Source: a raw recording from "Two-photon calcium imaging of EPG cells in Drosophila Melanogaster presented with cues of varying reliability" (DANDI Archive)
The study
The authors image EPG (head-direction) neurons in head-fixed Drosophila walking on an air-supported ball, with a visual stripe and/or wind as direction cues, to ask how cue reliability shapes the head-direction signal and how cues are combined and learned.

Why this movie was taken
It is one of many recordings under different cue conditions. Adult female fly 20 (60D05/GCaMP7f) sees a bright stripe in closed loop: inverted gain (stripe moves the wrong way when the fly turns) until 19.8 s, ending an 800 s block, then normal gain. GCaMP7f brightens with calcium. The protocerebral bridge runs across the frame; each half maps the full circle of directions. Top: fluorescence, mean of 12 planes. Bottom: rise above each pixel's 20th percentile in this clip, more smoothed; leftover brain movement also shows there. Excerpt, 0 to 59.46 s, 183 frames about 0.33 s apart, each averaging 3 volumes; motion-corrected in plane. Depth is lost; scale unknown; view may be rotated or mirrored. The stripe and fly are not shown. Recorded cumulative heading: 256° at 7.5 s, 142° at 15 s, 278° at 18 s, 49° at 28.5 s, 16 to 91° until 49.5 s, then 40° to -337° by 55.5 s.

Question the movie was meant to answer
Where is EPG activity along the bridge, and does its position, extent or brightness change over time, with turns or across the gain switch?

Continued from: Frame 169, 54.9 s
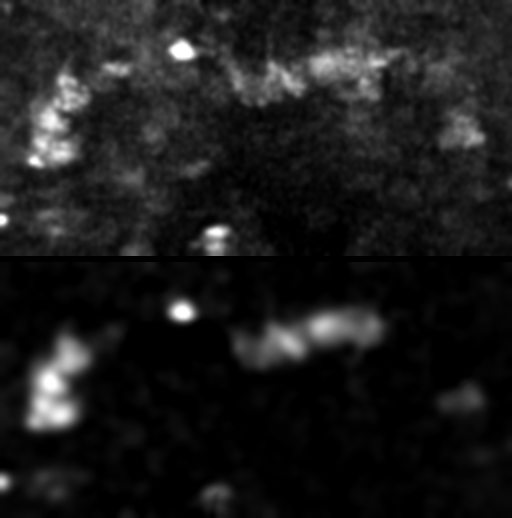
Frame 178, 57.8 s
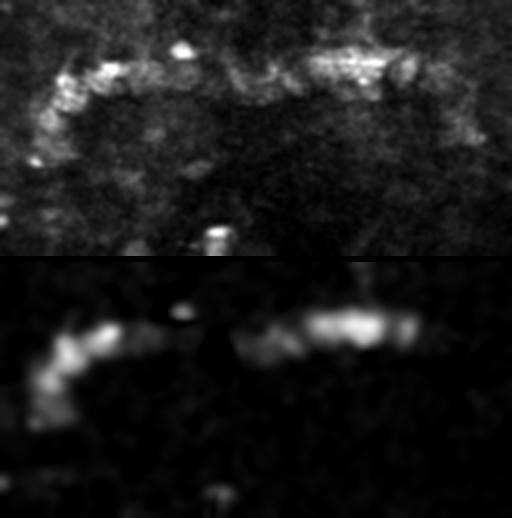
The EPG bump completes its lap, slips back, then rotates forward again away from the seam. At 55.5 s calcium climbs the lateral arm of one half (frame left) while the other half's lateral tip nearly goes dark. The bump is now close to where it was at 48.4 s. Since 49.5 s it has moved about 330° for a recorded heading fall of 377°, a tracking ratio near 0.9 over the whole turn. By 55.9 to 56.2 s the tip and midline patch rekindle, so the bump has retreated by nearly one glomerulus through renewed firing, not decay.

By 56.8 s it has returned forward and roughly holds. At 57.8 s the first copy is brightest in its upper arm with a faint glow more medially, and the other recruits the next glomerulus toward its lateral arm. The advance from 56.2 s is roughly 60°. Recorded heading stays at -337 to -336° from 55.5 to 57.0 s and reaches only -352° by 58.5 s, so neither the slip nor most of the advance is explained by sustained turning. The bump may be settling after the fast turn, or following brief turns between samples.

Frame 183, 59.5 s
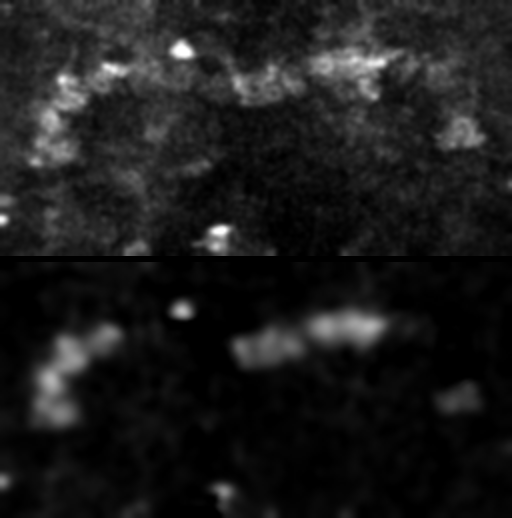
The EPG bump backs slowly toward the seam of the map, dimming and spreading as it goes. The leading glomerulus, next to the lateral arm of the half at frame right, loses about half its calcium by 58.2 s, and the faint medial glow in the other half vanishes. The main peaks hold almost in place to 59.1 s while the midline patch strengthens. By 59.5 s activity has moved down the first half's lateral arm and the other half's lateral tip has lit. The shift is somewhat under one glomerulus, about 35°, in 1.6 s.

GCaMP7f decay may contribute to the fading edge, but the tip and midline patch need renewed firing. The last recorded headings, -336° at 57.0 s and -352° at 58.5 s, show no rise, so this retreat is not yet explained by a turn; slow turning would fit the lower, broader activity.

Across the clip, activity shows no change in extent or brightness at the switch, and is brightest during and after the late turn. Falling heading moves the bump forward under both gains. Because the stripe reversed its relation to turning and the bump did not, self-motion probably sets the direction throughout. The bump moved about half as far as the fly under inverted gain and almost as far under normal gain, so the stripe may have opposed it. Whether a learned mapping persists stays open.

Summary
EPG neurons hold one heading bump on the ellipsoid body ring, copied into each half of the bridge. The copies moved together throughout, rotating in the same sense on a repeating map. Under inverted gain, the bump wavered, stepped forward at 8 and 12.4 s, jumped back at 13.4 s, continued back by 15.7 s and swept about 85° forward by 18.6 s. It held through the 19.8 s switch, then stepped forward again by 20.9 s. From about 22 to 47 s it mostly rocked across the seam of the circular map, lighting both ends of each half, in step with heading. It then ran ahead, covering about 135° from 44.8 to 48.4 s while heading fell about 40°. As heading fell 377° from 49.5 to 55.5 s the bump went nearly once around (about 330°), trailing at first and catching up, then slipped back, advanced and retreated by 59.5 s with little recorded turning. Forward movement went with falling heading under both gains, as expected of PEN drive, which moves the bump in other work (PMC5440168). Delta7-linked inhibition probably helps silence trailing neurons.

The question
The movie largely answers it. Position is clear: activity occupies a few glomeruli per half, usually two to four, and shifts repeatedly (0.0, 15.7, 39.2, 51.3 s). It goes with turning: in 1.5 s steps the bump moved opposite to heading in both blocks, about 0.45° per degree under inverted gain and 0.9 under normal gain before the late turn. The stripe reversed its relation to turning at the switch but the bump did not, so the bump's direction probably follows self-motion. The compass-to-heading offset wandered under inverted gain and was steady from 19.8 to about 47 s. Brightness and extent vary: the bump is dim and broad near 9.8 s, broad near 49.7 and 59.5 s, and brightest in the fast turn (50.6 s). Nothing jumps at 19.8 s. One switch in one fly cannot show a learned mapping.

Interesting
1. Under inverted gain the bump kept the self-motion sign but moved about half as far (15 to 18 s: heading rose 136°, the bump moved about 30 to 55°). Three other flies of this dataset, with stripe or wind in normal closed loop, gave about 0.8. Opposing stripe input may reduce bump gain. The sign is fairly certain; the reduced size is moderately so, resting on 13 steps. Regress bump velocity on turning velocity over the whole blocks, then in darkness.

2. The bump often holds, slips back and leaps 40 to 75° in one or two frames (12.4, 13.4, 50.0, 54.9 s), and some moves have too little recorded turning (12.4, 48.4, 57.8 s). It could be following brief turns missed by 1.5 s heading samples, or leaving and regaining favoured positions. The jumps are fairly certain; the cause is not. Align them with full-rate heading, and test whether holds recur at the same glomeruli.

3. A compact spot beside the bridge is dim early and at 15.7 s, bright in the seam period (27.1, 37.6 s), and follows bump position with a lag of about one frame. A thin process joins it to the bridge near the midline (52.6 to 52.9 s), and it is brightest with the medial-most glomerulus of that half. It is probably the cell body of an EPG neuron tuned near the seam. Moderate confidence, since movement explains a little of its flicker. Use a static second fluorophore and volumetric tracing.

